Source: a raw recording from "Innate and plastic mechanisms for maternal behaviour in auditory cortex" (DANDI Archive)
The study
The authors image calcium in excitatory or inhibitory neurons of the auditory cortex of female mice while playing pure tones, pup distress calls, or calls morphed in tempo. They ask how much of the cortex's sensitivity to pup calls is innate, and how experience with pups and oxytocin shape it.

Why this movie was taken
It is one of many recordings, not chosen for what it shows, and may be uneventful. The animal is a pup-naive virgin C57BL/6 female, never co-housed, on day 1 of 3 consecutive imaging days; this group controls for hearing calls under the microscope on repeated days. Prototypical pup calls (those with the most common interval between syllables) were played, but sound times are not stored. One grey panel shows in vivo two-photon imaging of a calcium indicator (type not recorded) in excitatory neurons; a cell brightens as calcium rises with firing. The clip is an excerpt, raw frames 959-1192 of 1220, 59.14 s at about 3.9 frames per second. It has a 3-frame running mean (0.8 s), which blurs fast changes, light smoothing, fixed contrast and 1.5-fold enlargement. Motion and bleaching are uncorrected; scale is unknown and the picture may be rotated or mirrored.

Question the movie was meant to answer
Do excitatory neurons in a pup-naive female change their calcium signal while prototypical pup calls are played, and if so which cells and when?

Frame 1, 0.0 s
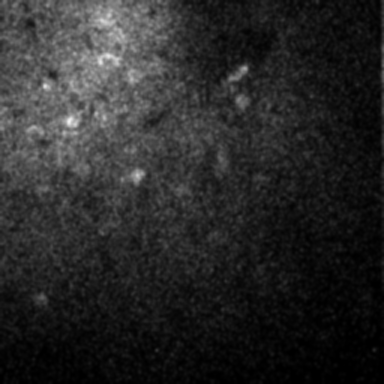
Excitatory neurons of the auditory cortex carry a calcium indicator here, set in a felt of labelled dendrites and axons, the neuropil. When such a neuron fires, voltage-gated channels let calcium in and the indicator brightens within a fraction of a second, then fades as calcium is pumped out and unbinds from the indicator. In awake rats, a sound strongly drives fewer than 5% of auditory cortical neurons at any instant [PMC2214813], and repeats of one sound activate differing ensembles in mice [PMC12685297], so a call may recruit only a few cells. The experiment asks whether pup calls at their typical tempo drive any of these cells in a female with no pup experience.

At this moment a handful of cell bodies stand above a diffuse neuropil glow. The brightest compact soma, the central soma, lies in strongly glowing neuropil with a ring-shaped soma to its left; other somata there are arc-shaped, as if the indicator is kept out of the nucleus. Narrow dark gaps are probably blood vessels, which contain no indicator. The neuropil dims steeply across the field, probably from uneven expression or optical access, so silent-looking regions may simply be poorly sampled. One frame cannot separate firing from high resting calcium or heavy expression; only a rise and fall in a fixed cell would show activity.

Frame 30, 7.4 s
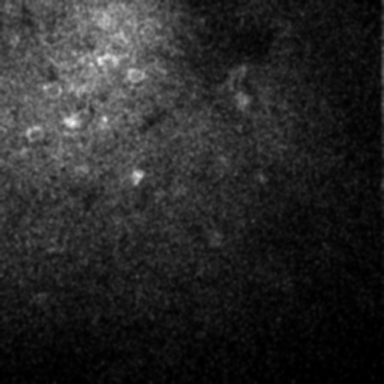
One excitatory neuron fires a clear burst here. The compact soma at the lower edge of the strongly glowing neuropil doubles in brightness by 0.8 to 1.0 s, then dims over about 4 s, losing half its gain in some 2.8 s. A fast rise and slow fall in a fixed cell body fits a short run of spikes letting calcium in, followed by pumping and slow unbinding from the indicator.

Two smaller spots light up later and separately. One, beside the central soma, is bright from about 2.3 s, peaks near 3 s and is gone by 5 s. The other, next to a small dark gap that is probably a vessel, rises from 3.3 s, peaks at 4.4 s and fades over the next 3 s. Both are smaller than most somata, so they may be dendrites cut in cross-section or the edge of a cell body; their rise and slow fall look like calcium, since the surrounding tissue is still as they rise. The staggered timing argues against one shared volley, though without sound times no event can be tied to a call.

A ring-shaped soma in the bright neuropil also brightens between 4.9 and 5.9 s, but the tissue moves slightly from 4.9 to 5.4 s, so modest firing and displacement cannot be told apart there.

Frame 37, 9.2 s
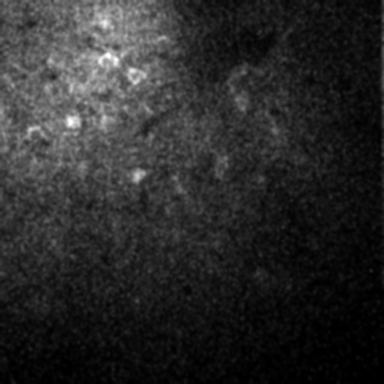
The population is nearly quiet here, with only weak, brief calcium changes. Two neighbouring somata in the brightest neuropil, one arc-shaped and one ring-shaped, dip until about 8.2 s and then brighten together by 9.0 to 9.2 s, and the central soma gains slightly by 9.2 s. The rises are small beside the burst of the first second, so they suggest at most a few spikes; a shared input or chance would both fit.

Short thin processes flash near the narrow vessel-like gap and beyond the lower soma from about 7.9 s and are almost gone by 9.2 s. They are probably dendrites with a brief calcium rise. The fixed pattern of cells and neuropil stays in register throughout, so a depth shift is a poor explanation. The ring-shaped soma to the left of the central one seems to lose its lower rim, but its flicker is no larger than expected from photon noise and says nothing about focus or firing. The lower soma shows no clear transient.

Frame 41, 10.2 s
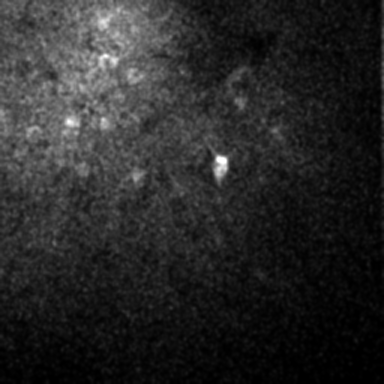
One excitatory neuron fires strongly here, the clearest response so far. The elongated soma beyond the brightest neuropil is barely visible at 9.2 s, then climbs through 10.0 s to become the brightest cell in the field, about tenfold above its surroundings' starting contrast, and holds near that level at 10.2 s. Such a rise fits a burst of spikes opening voltage-gated calcium channels; the running mean would stretch even an abrupt onset over about three frames. The indicator also reveals two thin processes, probably dendrites, leaving one end, and a tapering opposite pole. The signal is strongest where the dendrites emerge.

The surrounding tissue keeps its pattern and position, so refocusing cannot explain so large a gain in one cell while its neighbours stay flat or dim. The lower soma and the neighbouring arc- and ring-shaped somata sink back from their small earlier rises. Activity therefore looks sparse, and whether a call triggered this burst cannot be told.

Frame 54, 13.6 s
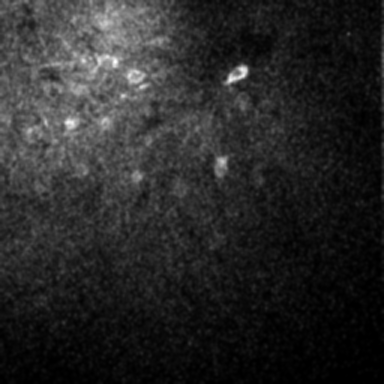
Activity passes between different neurons: one recovers while others fire in turn. The elongated soma dims steadily from 10.2 s but is still above its starting level at 13.6 s, as calcium is pumped out and leaves the indicator; so long a tail suggests a burst, perhaps with added spikes.

By 12.5 s several thin segments light up together in the brightest neuropil, two of them converging on a point, and they fade together by 13.6 s. They are probably dendrites, possibly of one neuron whose soma lies outside the plane, filled with calcium by back-propagating spikes or a dendritic spike. Nearby somata keep their outlines, so refocusing alone is a poor explanation.

Between 13.1 and 13.6 s a faint soma near the dark, vessel-like region fires strongly, its cytoplasm bright around a dark nucleus and a tapering process. A ring-shaped soma in the bright neuropil also strengthens, though its earlier flickering leaves focus possible. These staggered onsets look like sparse firing, not one shared volley.

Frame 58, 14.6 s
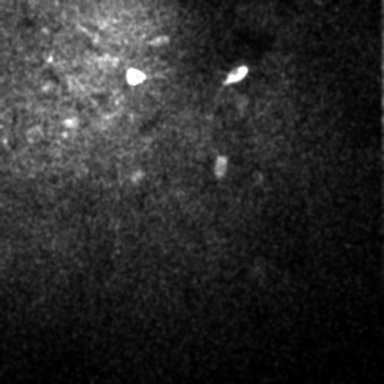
A second excitatory neuron joins in while the first is still active. The ring-shaped soma in the bright neuropil climbs steadily from 13.6 s and becomes the brightest cell by 14.6 s, its outline a triangle with a faint process, probably a dendrite, leaving the pointed end. This pyramid-like shape fits an excitatory cell. The continued climb suggests repeated spikes adding calcium faster than it is cleared; display saturation by 14.6 s hides any further gain. Such a gain in one fixed cell settles the earlier doubt about focus: this neuron is firing.

The soma near the vessel-like region brightens further and stays high, so the two responses now overlap, with this one leading by roughly half a second. They could share an input, perhaps a call, or coincide by chance. In both, the dark nucleus nearly disappears, probably through display saturation and out-of-focus light, though calcium entering the nucleus is possible.

The elongated soma wavers without a clear burst. The segments that lit before 13.6 s fade, and from 14.3 s different thin segments and spots light up around the pyramid-shaped cell. Their timing with its soma suggests some are its own dendrites filling with calcium.

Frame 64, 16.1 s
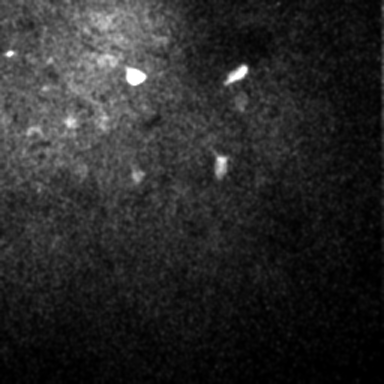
Two excitatory neurons hold high calcium rather than recovering. The pyramid-shaped soma in the bright neuropil stays saturated through 16.1 s, so continued spiking and slow clearance cannot be told apart. The soma near the vessel-like region also stays bright, but is dimmer and slimmer by 16.1 s, as calcium begins to clear.

The elongated soma, still partly raised from its burst near 10 s, dips by 14.8 s and then brightens by about half again by 15.9 s, most at the end where a dendrite emerges. The tissue around it stays in register, so a few new spikes are the likelier cause.

The thin segments around the pyramid-shaped cell, probably dendrites, peak near 15.1 s and fade by about 15.6 s while the soma stays bright. Thin processes hold little calcium for their surface and can clear it sooner, though the clipped soma hides its own early decline. A small spot at the tissue's far edge appears from 15.6 s and strengthens; it is probably a neurite with rising calcium.

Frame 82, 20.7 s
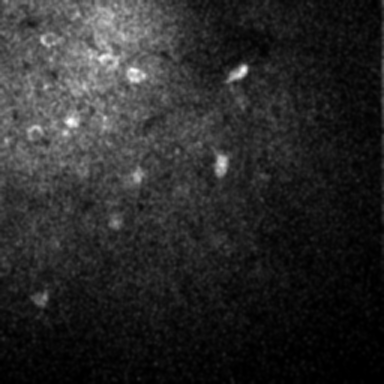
Firing moves on to other excitatory neurons while the pyramid-shaped cell recovers. That cell stays saturated until about 16.9 s, then dims, and its dark nucleus reappears from 18.4 s as calcium is cleared. The nucleus returning as the cytoplasm fades supports saturation and out-of-focus light as the reason it vanished.

The elongated soma dims by 16.9 s, then jumps by 17.7 s, its strongest signal so far, and decays slowly, still well above its starting level at 20.7 s. This fast rise and slow fall, with no matching change in the lower soma, shows a new burst. The soma near the vessel-like region fires again too, rising by about a third from 17.7 to 18.7 s before it was anywhere near recovered.

Two somata in the dim tissue, previously faint or invisible, emerge separately: one from 18.4 s, strongest near 19.7 s, the other from 19.5 s, peaking at 20.2 s and already dimming by 20.7 s. Both probably fired, so weak neuropil does not mean silent cells. At 20.7 s a ring-shaped soma lights up at the edge of the bright neuropil, probably the start of another cell's burst.

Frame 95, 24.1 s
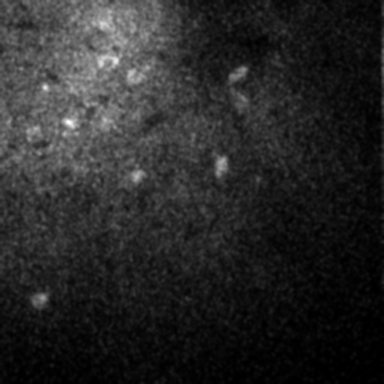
Firing winds down in most excitatory neurons, after one brief new burst. The ring-shaped soma that emerged at 20.7 s at the edge of the bright neuropil peaks by 21.2 s, loses half its gain in about 0.8 s and is only a trace by 23.6 s. Its quick recovery, beside the slow ones of cells that stayed bright for seconds, fits only a few spikes and little calcium to clear.

The small spot next to a small dark gap, perhaps a neurite or the edge of a cell, brightens from 22 to 23.6 s. The pyramid-shaped soma sinks toward the neuropil level by 24.1 s, and the soma near the vessel-like region also dims, fitting continued calcium clearance. The elongated soma dims until 22.5 s, then brightens again by about a third at 23.6 s, as if a few more spikes interrupt its recovery. Of the two somata in dim tissue, the one nearer the lower soma fades by about 22.5 s. The farther one dims until 23.3 s, then nearly doubles by 24.1 s, a second burst some 5 s after its first. No shared volley appears.

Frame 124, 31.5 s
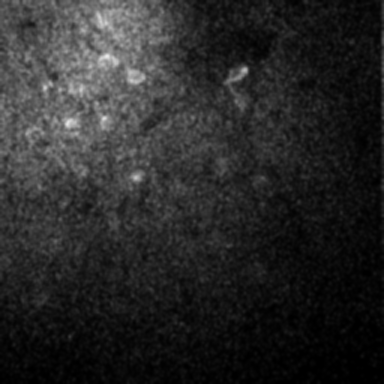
The soma near the vessel-like region fires again after recovering. It dims from 24.1 s almost to background by 28.9 to 30.2 s, then rises from 31.0 s and by 31.5 s stands out as a bright cytoplasm around a dark nucleus, with its tapering process. The signal is so far much smaller than at 14 s, so probably fewer spikes are involved. The cell just below it changes little. The same neuron firing again within about 18 s could reflect repeated calls or spontaneous activity.

The pyramid-shaped cell, back near its resting level, also fires briefly: it doubles from 27.6 to 28.4 s and is nearly down by 29.4 s. The arc-shaped soma beside it brightens on one side over the same second and stays up until about 29.4 s. The rise precedes a slight tissue movement at 28.7 to 29.4 s, which may distort only the decline.

Elsewhere calcium clears: the elongated soma fades to a trace by 27.6 s, and the far soma in dim tissue is almost gone by 31.5 s. At 26.1 to 26.6 s a small spot flares beside a long, thin process, probably a dendrite; the process vanishes by 27.6 s and the spot by 28.2 s. The tissue holds still then, so a brief calcium rise is likelier than a change of depth.

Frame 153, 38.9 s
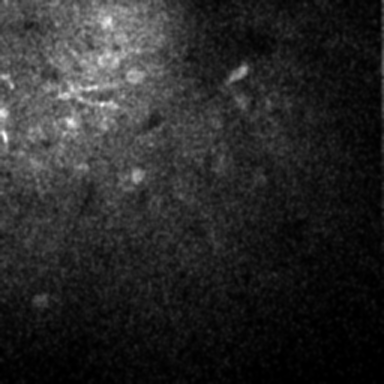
Three excitatory neurons begin firing within about 1 s. The pyramid-shaped cell in the bright neuropil rises from 33.5 s, peaks at 34.1 to 34.6 s and is most of the way down by 36.4 s. Its nucleus stays dark at the peak and its decay is faster, so this burst was probably shorter than the one at 14.6 s. Thin segments around it, some of the same ones that lit at 15 s, brighten with it, so they are probably its dendrites. The far soma in dim tissue starts next, at about 34.1 s. The soma near the vessel-like region, which had been fading, starts last, jumps from 34.6 s to saturation by 35.3 s, and decays by 38.9 s. Shared drive, perhaps a call, is plausible, though chance remains possible and most neighbours stay flat.

Thin processes then light up: a wavy one at 36.4 to 36.9 s, many segments at 37.4 to 37.9 s, and by 38.9 s two converging branches plus pieces at the tissue edge. The segments at 37.6 s include those seen at 12.5 s. The same set lighting twice, after a slight tissue movement near 35.6 to 36.1 s is over, makes calcium carried along dendrites, perhaps of a neuron whose soma is out of plane, the likeliest reading.

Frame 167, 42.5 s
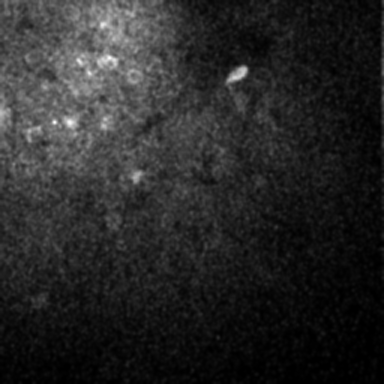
The excitatory neuron near the vessel-like region fires again, its third burst in about 10 s. Its soma brightens from 40.2 s, saturates at 40.7 to 41.2 s, dims by 42.0 s and is turning up again at 42.5 s, while the cell just below stays flat. The far soma in dim tissue, which peaked with it at 35.3 s, fades instead, so the two are not reliably driven together; this weakens the case for shared input.

The converging, probably dendritic branches fade by about 39.5 s, and so does one piece at the tissue edge, while another there peaks at 39.9 s and lasts until about 41 s. Cells and neuropil stay in register, so calcium clearance, at different times in different processes, explains this better than a change of depth. A spot near one branch flares from 39.7 s, peaks at 40.2 s and is gone by about 41 s, most simply a brief calcium rise in a neurite.

The arc-shaped soma in the bright neuropil flickers on its rim at 41.2 to 42.0 s, but no more than at other quiet times, so no firing can be read from it.

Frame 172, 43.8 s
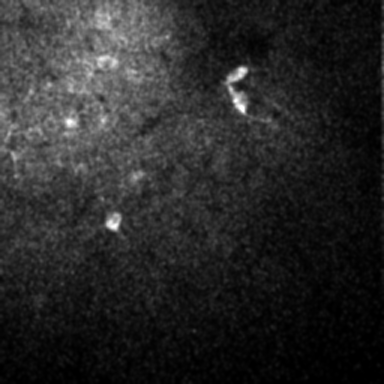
Two quiet excitatory neurons fire in turn while a third bursts again. The vessel-side soma leads, rising by about half from 42.5 to 43.0 s on top of its unfinished recovery, then starting to decline. The dim-tissue soma nearer the lower soma is faint at 42.5 s, climbs steeply from 42.8 s through 43.3 s, then levels off with a bright cytoplasm around a dark nucleus, as expected when a burst's calcium influx slows. About half a second later the cell just below the vessel-side soma, silent until now, rises from 43.3 s and is still climbing at 43.8 s. Its indicator also shows a thin process, probably a dendrite, leaving the lower end. The elongated soma farther below this pair stays quiet.

Three onsets within a second allow a shared input, perhaps a call, or a chain from one cell to the next, but the far dim-tissue soma fades and most cells stay flat. Thin, probably dendritic segments appear at the edge of the bright neuropil at 43.8 s. The tissue pattern does not shift, so these rises are calcium, not refocusing.

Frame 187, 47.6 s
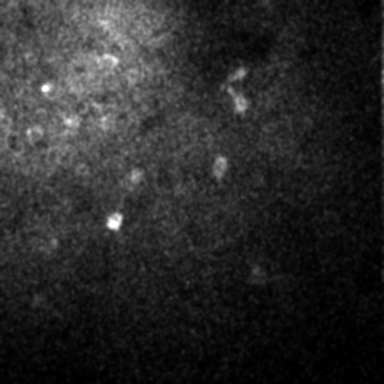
The active excitatory neurons trade places: the vessel-side pair recovers while a dim-tissue cell fires again. The lower cell of the pair is saturated by 44.0 to 45.6 s, then dims through 47.6 s, and its thin process fades by 45.6 s. The vessel-side soma fades too, as expected when spiking stops and calcium is cleared.

The dim-tissue soma nearer the lower soma loses over half its gain by 45.1 s, partly recovers from 45.6 s, and climbs steeply from 47.1 s to saturation at 47.6 s, while the lower soma stays nearly flat. A second strong burst about 4 s after the first fits, and could follow a repeated call or be spontaneous. The elongated soma below the pair, quiet since about 27 s, begins to rise at 47.4 s and stands out at 47.6 s. A fainter cell farther into the dim tissue also shows from about 46.5 s. Both are probably starting to fire.

Branching, probably dendritic segments at the tissue edge peak near 45.3 s and vanish by about 46 s. The compact spot next to a small dark gap doubles at 46.1 s and stays bright. The tissue holds its place through this exchange, so separate calcium rises are likelier than one depth shift.

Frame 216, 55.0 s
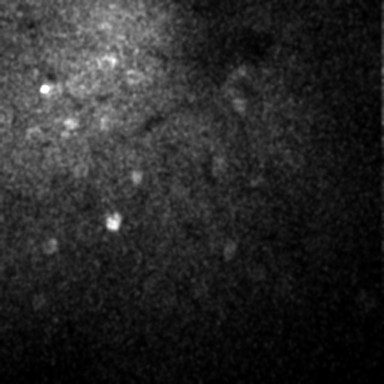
The dim-tissue excitatory neuron nearest the lower soma keeps firing while others join it briefly. It dims until 49.4 s, recovers by 50.2 s, stays high to 51.5 s, sinks by 53.0 s and rebounds by 53.8 s, as if repeated bursts refill calcium before it clears. The tissue moves slightly at 49.4 to 50.9 s and again near 52.2 s, so a short dip at 50.7 s, shared with the central soma, is probably displacement; the slower falls and the last rebound are not.

Two other structures brighten with that rebound. A soma deeper in the dim tissue, barely visible at 52.5 s, rises from 53.0 s, peaks at 53.5 to 53.8 s and is at less than half by 55.0 s, after a short burst. The compact spot next to a small dark gap fades until 53.3 s, then almost quadruples by 54.0 s. All three rise within about half a second while the tissue is still, which allows shared drive, perhaps a call, though most cells stay flat.

The elongated soma peaks at 47.9 s, then dims apart from a modest rebound at 52.0 s. The vessel-side pair fades toward a trace, consistent with calcium clearance. A faint soma in the dim tissue brightens from about 53.8 s and is still rising at 55.0 s, probably firing weakly.

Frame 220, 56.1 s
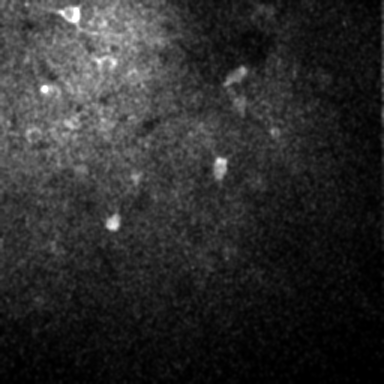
Three excitatory neurons fire in quick succession, one of the tightest groupings so far. The vessel-side soma rises first, from 55.3 s, regains its tapering process and peaks by 55.8 s, at less than half its level of 35 s. The elongated soma below the vessel-side pair and a pyramid-shaped cell at the very edge of the imaged bright neuropil are near background until 55.6 s, then climb steeply together. Both are still rising at 56.1 s, so their calcium influx probably continues. This second pyramid-shaped cell was silent until now and is not the one that fired at 14.6 and 34 s, which stays quiet here. It keeps a dark nucleus, and thin processes, probably dendrites, leave two of its corners, one of them curving far into the neuropil.

The close timing allows a shared input, perhaps a call, but different cells accompany the vessel-side neuron from one occasion to the next, and the cell just below it barely changes now.

The tissue moves slightly from about 55.8 s, when the central and lower somata dim. That may help the faint dim-tissue somata fade, but cannot produce two such large rises.

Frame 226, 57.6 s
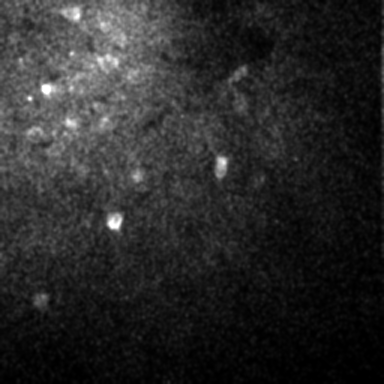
The three excitatory neurons that had just fired stop gaining calcium, and another follows. The pyramid-shaped cell at the edge of the field peaks at 56.3 to 56.6 s, then loses half its gain in about 1.3 s, and its processes fade too. Such a decay matches calcium clearance after a short burst, like that of the other pyramid-shaped cell after 34.6 s. The vessel-side soma fades over the same frames, while the elongated soma peaks near 56.3 s and stays high, perhaps still spiking.

The far soma in the dim tissue rises from 56.3 s and peaks by 56.8 to 57.1 s, modest firing within about half a second of the group.

The persistently active dim-tissue soma dims until about 56.6 s, then returns to near saturation by 57.6 s as a ring around a dark nucleus. The lower and central somata dip and recover in step with it, because the tissue is displaced from 55.8 to 56.8 s and then settles. Most of this swing is therefore movement, though a small added burst is possible. A small spot new at 57.6 s, while the tissue is steady, is probably a neurite with rising calcium.

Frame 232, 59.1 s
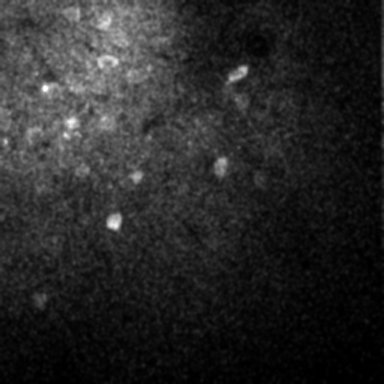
The excitatory neuron near the vessel-like region fires again, about 3 s after its last burst. Its soma, faint at 57.6 s, climbs from 58.1 s, peaks near 58.4 to 58.6 s with its tapering process visible, then begins to dim. The cell just below stays faint and the tissue is steady, so this is new calcium influx, not refocusing. The other members of the recent group do not rebound with it: the elongated soma and the pyramid-shaped cell at the edge of the field keep dimming, fitting calcium clearance.

The persistently active dim-tissue soma dims modestly, so it too is probably clearing calcium faster than it gains it, and the far dim-tissue soma sinks back. A small spot near the bright neuropil, probably a neurite, is gone within about a second.

Over the whole clip, excitatory neurons in this pup-naive female are clearly active, but sparsely: a few cells fire repeatedly, sometimes close together, and often alone. Some may be answering calls, but without sound times evoked and spontaneous firing cannot be separated.

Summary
Excitatory neurons of the auditory cortex report firing here through their calcium indicator: spikes admit calcium and a soma brightens within about a second, then fades over one to several seconds as calcium is cleared. Activity is sparse and moves between cells. The elongated soma below the vessel-side pair fires near 10, 17.5, 47.5 and 56 s. The vessel-side neuron fires repeatedly (from 13.3, 18, 31, 34.6, 40.2, 42.5, 55.3 and 58 s); the cell just below it fires once, from 43.3 s. A pyramid-shaped neuron in the bright neuropil fires near 14.6, 28 and 34 s, and a different one at the edge of the field only at 56 s. A dim-tissue neuron, briefly active near 20 s, fires from 43 s and is still bright at 59.1 s. Thin, probably dendritic processes light up and fade. The tissue is mostly still; it shifts slightly near 5, 29, 36, 49.5 to 52 and 56 s, which affects only small changes at those times.

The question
The movie answers this partly. Some excitatory neurons in this pup-naive female clearly change their calcium signal: the vessel-side cell and its neighbour below, the elongated soma, two pyramid-shaped cells, a ring-shaped cell near 21 s, the lower soma in the first second, and three dim-tissue neurons. Most visible cells change little or ambiguously. Whether calls caused any of this cannot be answered: sound times are missing, there is no silent control period, and spontaneous firing looks the same. In another minute recorded from the same field that day, with prototypical and non-prototypical calls, several of the same cells were active again, while both pyramid-shaped cells and the persistently active dim-tissue cell were quiet, so who fires varies between recordings. Nor can one animal say anything about innateness. Uneven labelling means that cells that look quiet may have been missed.

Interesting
1. Small groups of neurons start firing within about a second of each other: vessel-side and pyramid-shaped near 14 s, these two and the far dim-tissue cell near 34.5 s, the vessel-side pair and another dim-tissue cell near 43 s, and the vessel-side, elongated, edge pyramid-shaped and far dim-tissue cells near 56 s. Shared input, perhaps from a call, could do this. Confidence is low: the members and the leader change, the vessel-side cell also fires alone, and onsets pair up within 1 s only slightly more often than chance predicts (10 pairs against about 7.5). Aligning traces to the sound log, with shuffled and silent controls, would test it.

2. The dim-tissue neuron stays raised from 43 s after long quiet. It loses over half its gain in about 1.3 s between bursts, so it clears calcium normally and is probably kept bright by repeated firing. I am fairly sure of the rise, unsure what drives it. Simultaneous electrical recording and longer imaging would show whether it has entered a persistently active state.

3. Dendrite-like segments light in repeatable sets. One set lights at 12.8 and again at 37.6 s without an obvious parent soma; another surrounds the first pyramid-shaped cell and lights with it at 15 and 34 s. They are probably dendrites carrying back-propagating or local dendritic spikes, the second set belonging to that cell. Confidence is moderate that these are calcium events, since the tissue is still at those times, and low on the type of spike. Fast volumetric imaging with a structural marker, in sparsely labelled cells, would decide.

